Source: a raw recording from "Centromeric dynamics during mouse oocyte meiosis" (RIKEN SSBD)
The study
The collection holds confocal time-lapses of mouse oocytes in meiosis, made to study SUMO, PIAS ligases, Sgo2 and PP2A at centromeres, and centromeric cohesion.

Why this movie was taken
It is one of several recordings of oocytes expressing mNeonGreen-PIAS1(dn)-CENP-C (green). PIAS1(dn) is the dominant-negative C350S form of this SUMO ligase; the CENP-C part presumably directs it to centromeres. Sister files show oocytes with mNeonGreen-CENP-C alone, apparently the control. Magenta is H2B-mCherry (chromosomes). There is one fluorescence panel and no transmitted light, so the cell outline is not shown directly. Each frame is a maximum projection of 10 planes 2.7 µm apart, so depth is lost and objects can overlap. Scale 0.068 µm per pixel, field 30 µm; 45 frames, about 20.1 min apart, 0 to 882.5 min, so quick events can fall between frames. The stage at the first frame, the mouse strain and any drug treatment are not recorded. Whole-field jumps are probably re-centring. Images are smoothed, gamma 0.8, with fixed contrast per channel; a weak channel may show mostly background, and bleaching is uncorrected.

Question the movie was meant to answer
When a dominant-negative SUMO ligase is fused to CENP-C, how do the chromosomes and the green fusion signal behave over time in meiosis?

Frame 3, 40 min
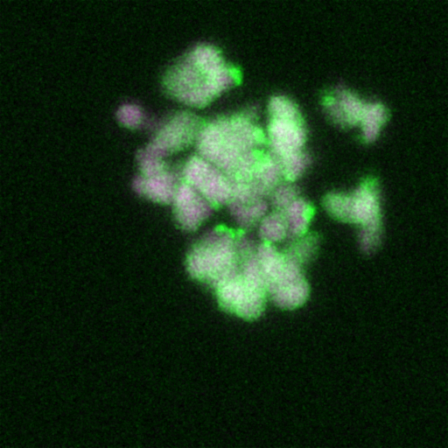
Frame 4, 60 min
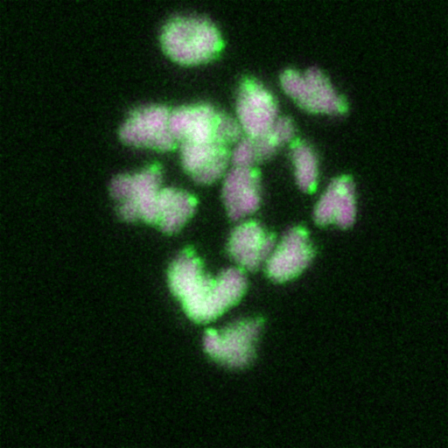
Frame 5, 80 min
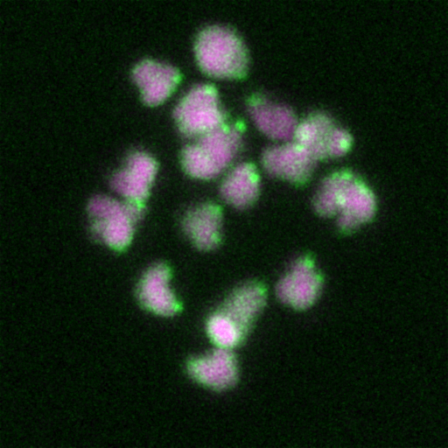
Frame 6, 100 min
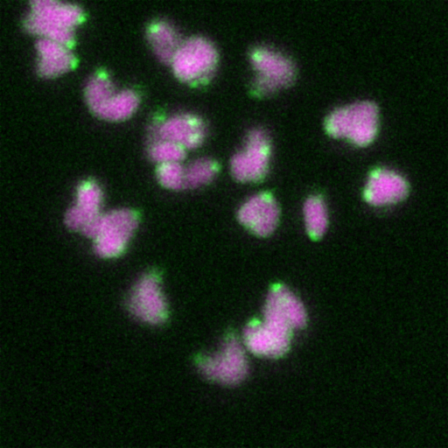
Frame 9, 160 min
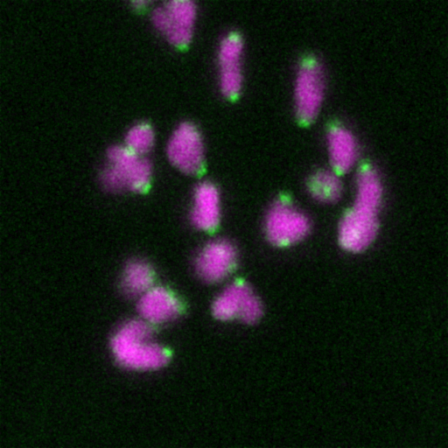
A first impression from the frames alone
The fusion coats whole chromosomes in two pulses, on meiotic resumption and around anaphase I, with a centromere-restricted phase between. Seen: the coat rises abruptly between 20 and 40 min, fades to mainly centromeric by about 160 min, returns at 381-421 min, and is largely gone again by 441-461 min. The second pulse occurs although the total fusion signal has been declining, so it is redistribution. My notes say CENP-C alone does this too. Inference: CENP-C nucleosome binding on arms is gated by the cell cycle. Falling Cdk1 activity fits the second pulse; the first may reflect access at envelope breakdown or still-rising Cdk1. The second pulse could serve as a label-internal clock for anaphase I. Why it ends in about 40-60 min without a nucleus forming is unexplained, though Cdk1 reactivation for meiosis II would fit.

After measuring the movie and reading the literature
Centromere protein briefly recoats whole chromosomes after meiosis I
In all four egg cells filmed clearly through the end of the first meiotic division, a tagged centromere protein spread along whole chromosomes for a while after they separated and then withdrew; one of the four carried no SUMO-ligase mutant, and the cause is untested.

What is missing comes first: Cdk1 was neither measured nor changed, no unrelated tagged protein was filmed, only projections are available, and only one dividing CENP-C-alone oocyte could be examined. The cause is therefore open.

What is seen is two episodes of whole-chromosome labelling. As the germinal vesicle breaks down, the fusion floods the chromosomes: arm signal relative to H2B goes from nothing at 0 min to 1.12 at 40 min, then falls to 0.19 by 160 min and 0.07 by 361. It returns at 381-421 min (0.16, 0.21, 0.23) and is nearly gone at 441-461.

The second, smaller episode appears in 4 of 4 dividing oocytes with usable frames: PIASdn L16, L14, L26 and CENP-C L7. In PIASdn L13 the key frames are missing. Two of two CENP-C oocytes that never enter anaphase I lack it. The mutant ligase is thus not required, on the strength of one oocyte.

Could projection make it? In part. Packing neighbouring frames' chromosomes into the same outline reproduces up to about half the level in three oocytes, not all of it. Compact meiosis II plates show almost none, although their spots are dimmer; after scaling to spots the pulse still stands out. Axial blur was not simulated. At 381 min part of the ratio rise comes from dimmer H2B.

The first reader placed the pulse around anaphase I; it chiefly follows segregation. In L26 both sets are apart while arms are still at baseline, and the coat appears in the next frame. In L14 there is a slight early rise, then the main one. It lasts about 40-75 min and goes as chromosomes disperse for meiosis II.

The origin of the extra protein is undecided. Spots stay steady in L16 and L14 but fall in L26 and L7, and cytoplasm is too close to the display floor to measure. So 'redistribution' is plausible, not shown.

Cyclin B1 is lowest soon after anaphase I onset, and in chicken cells Cdk1 phosphorylation favours CENP-C on CENP-A nucleosomes, so a Cdk1 dip would fit. A general rise in chromatin stickiness fits equally.

The first pulse has a simpler component: the fusion gains access at breakdown in 4 of 4 fusion oocytes. In CENP-C alone it is clear in 2 of 3 and measure-dependent in L14. Its fade is partly overall signal loss. The two pulses need not share a mechanism.

The nearest paper opened, PMC8942963, shows cell-cycle control of CENP-C mobility; the transient arm signal in oocytes is what remains new. The likely source paper, Ding et al. 2018, was not readable and may show it.

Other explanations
Packing, projection and axial blur: can supply up to about half of the level by simulation; axial blur was not simulated and MII plates are an imperfect match because their spots are dimmer. As the whole explanation, 10%.
Depth, focus or colour-dependent brightness: set moves to the cortex; the ratio change recurs in four oocytes and is absent in cortical MII plates, but wavelength effects were not corrected. 5%.
PIAS1(dn) or its SAP domain as cause: against, CENP-C alone does it, though in 1 of 1 dividing oocyte. It may change amplitude; contrast is set per movie, so this cannot be compared. 8%.
General regain of chromatin affinity by many proteins, or by excess reporter: not excluded, no other tagged protein filmed; 35%, overlapping with the Cdk1 reading.
Release from centromeres onto arms: spots steady in 2 of 4, lower in 2 of 4; 15% as main source.
New synthesis: would not explain loss within 20-40 min; 10%.
SUMO-dependent recruitment in telophase: untested; 10%.

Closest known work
Nearest opened: PMC8942963 (opened), FRAP in chicken DT40: CENP-C mobile in interphase, immobile in mitosis through CENP-A binding; cites Watanabe 2019 that CDK1 phosphorylation helps that binding. Same: cell-cycle control of CENP-C binding. Left as new: a transient whole-chromosome signal between meiosis I and II in mouse oocytes.
PMC12436617 (opened): cites Ding 2018 for SUMO/PIAS after anaphase I, and a proposal that Cdk1 only partially recedes between divisions; about cohesion, no CENP-C passage found.
PMC6168559 (opened): Cdk1 inactivation and cyclin B1 minimum after anaphase I onset in mouse oocytes; about spindle and cortex.
PMC5472775 (opened): CENP-C domains on CENP-A nucleosomes; no arm result in passages read.
PMC10721191 (abstract only): dynamic CENP-C in Drosophila prophase oocytes. PMC4236741 (abstract only): CENP-C mislocalised in CENP-A over-expressing cells, not a pulse.

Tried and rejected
Raw median green was confounded by spots, gamma and packing; replaced by percentile, spot-masked and filtered measures. A lasting difference between egg and polar-body sets was not seen in one frame (0.142 and 0.153). Duplicate frames: none flagged in the main movie. Far-field cytoplasm level is close to the display floor, so depletion of the cytoplasmic pool could not be tested. Fusion and control amplitudes were not compared because contrast is set per movie. The L7 simulation lines were cut off and are not used. My earlier claim that centromeres are not drained was withdrawn because 2 of 4 oocytes show lower spots. The delayed rise in CENP-C L14 was dropped as firm timing evidence because it is measure-dependent. Against a perfectly flat baseline, non-dividing CENP-C L15 drifts slightly (filter 0.136 at frame 20, 0.179 at frame 30).

